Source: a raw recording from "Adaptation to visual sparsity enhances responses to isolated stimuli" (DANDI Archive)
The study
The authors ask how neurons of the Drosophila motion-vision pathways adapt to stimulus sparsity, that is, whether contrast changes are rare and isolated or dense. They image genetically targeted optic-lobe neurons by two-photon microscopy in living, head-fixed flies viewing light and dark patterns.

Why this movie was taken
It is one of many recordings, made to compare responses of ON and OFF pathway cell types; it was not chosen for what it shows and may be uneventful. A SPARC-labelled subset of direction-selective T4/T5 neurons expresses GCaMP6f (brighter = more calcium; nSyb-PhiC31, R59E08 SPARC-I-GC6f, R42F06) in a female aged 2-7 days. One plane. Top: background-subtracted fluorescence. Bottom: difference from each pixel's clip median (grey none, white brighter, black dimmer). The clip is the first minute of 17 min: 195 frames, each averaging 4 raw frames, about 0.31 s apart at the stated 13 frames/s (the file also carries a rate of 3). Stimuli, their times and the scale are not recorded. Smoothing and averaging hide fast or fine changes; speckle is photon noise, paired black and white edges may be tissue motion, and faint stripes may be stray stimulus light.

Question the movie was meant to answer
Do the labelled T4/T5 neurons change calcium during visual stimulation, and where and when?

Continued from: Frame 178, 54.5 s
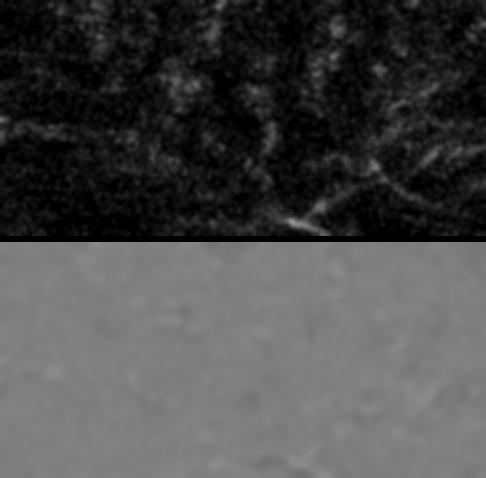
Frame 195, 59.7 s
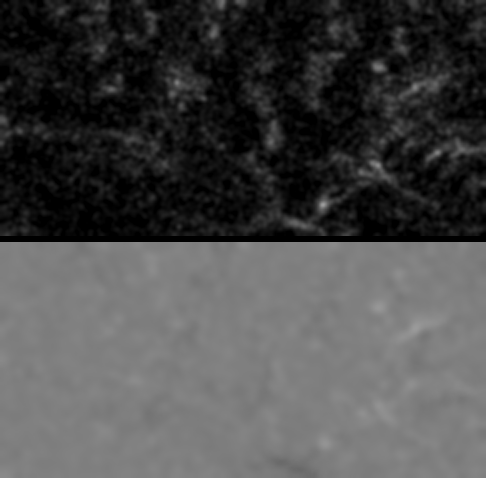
The labelled T4/T5 cells stay quiet until about 57.8 s, then show only a weak, local change that may be a small calcium rise or a shift in depth. At 58.5–58.8 s the bead, the oblique link, its branch point and the wavy branch beyond rise together, along with short oblique segments nearby and a small distant spot. One branched cell receiving brief, weak input could do this. However, the edge neurite, slightly raised at 57.2–57.8 s, falls below its median by 59.7 s while the bead stays a little raised. Such opposite changes in touching processes suit refocusing better than firing.

The bead now changes with the link and not with the edge neurite, so the join to the edge neurite that I favoured at 46.8 and 54.5 s looks doubtful; two overlapping cells are likelier.

Photon noise in the unlabelled background begins to climb at about 58 s, as it would if the fly's screen were brightening and leaking stray light, so these weak rises may be the start of a response.

Across this minute, the best evidence for calcium remains the brief, confined rises in bouton-like terminals that faded in place and recurred at the same sites. Their link to vision is still an inference, because no stimulus record comes with the clip.

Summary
T4 and T5 neurons compare brightness changes at neighbouring points of the eye. In other work, T4 prefers brightening and T5 darkening edges, each subtype prefers one direction, and axons end in four lobula plate layers (PMC5582866). Here a SPARC-labelled subset produced brief, local GCaMP6f rises separated by quiet.

An oblique segment rose strongly at 0.6 s. From 11.4 s, activity probably passed from a horizontal neurite and bouton-like cluster to the central processes (12.3–12.6 s), then to a terminal across the gap, which peaked at 13.8 s and cleared by about 15.7 s. A second run in the same direction, from 24.0 to 26.8 s, used some of the same boutons and some neighbouring ones, and decayed slowly to 29.2 s. The edge neurite and bead rose at 33.5 s and the far-edge swellings and central process at 34.8 s; the first cluster followed at 35.1 s, reversing its earlier order. One far-edge terminal fired at 41.8 s and again at 45.8 s, when other cells followed until 46.8 s. After about 50.5 s only weak changes appeared.

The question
Calcium very probably changes in some labelled T4/T5 processes. The best evidence is at 13.5–15.7, 33.5–34.8, 41.8–43.1 and 45.8–46.5 s, when bouton-like structures brightened strongly and faded largely in place. Several sets returned at the same sites: the central Y at 12.3 and 35.1 s, the cross-gap terminal at 13.8 and 26.8 s, and the far-edge terminal at 24.3, 41.8 and 45.8 s. At 34.8 s the far-edge swellings are intense; at 59.7 s they are near median. Sideways movement was negligible, but small focus changes cannot be excluded, especially at 23.4–24.9 s.

When it changes relative to vision is only indirectly visible. Photon noise in the unlabelled background rises near 10 s, falls near 24 s, rises near 34 s and falls near 48 s. A second fly's T4/T5 recording, also from its first minute, follows nearly the same schedule, so this is probably stray light from a screen brightening and darkening. Several large bursts fall near these changes, but those at 0.6 and 41.8 s do not, and the overlap is no better than chance could give with so few changes. The movie therefore suggests, but does not show, that vision drove the rises, and it cannot reveal preferred direction, separate T4 from T5, or test sparsity.

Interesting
1. The same boutons were recruited in different orders: cluster then central process at 12.0–12.3 s, central process then cluster at 34.8–35.1 s. A single edge repeated in one direction would not do this; different motion paths, or flashes reaching each receptive field separately, could. Confidence is moderate for the order and low for the cause; mapping each terminal's receptive field and direction preference with timed edges would test it.

2. The central Y rose strongly during both apparent brightenings (12.3, 35.1 s), while the far-edge terminal and a cross-gap segment rose near both apparent darkenings (24.3–27.4, 45.8–46.2 s). These could be T4 and T5 cells, respectively. Against this, the edge neurite rose at both kinds of change and the far-edge terminal also at 41.8 s. Confidence is low; the stimulus log, or separate ON and OFF edges, would decide.

3. The bead and edge neurite sometimes rose together (33.5, 46.8 s), but at 24.9 s the edge neurite was bright without the bead, and at 34.8 s the bead outlasted it. They may be two overlapping cells, compartments of one cell, or parts entering focus separately. Confidence is low; multicolour single-cell labelling and volumetric imaging would decide.

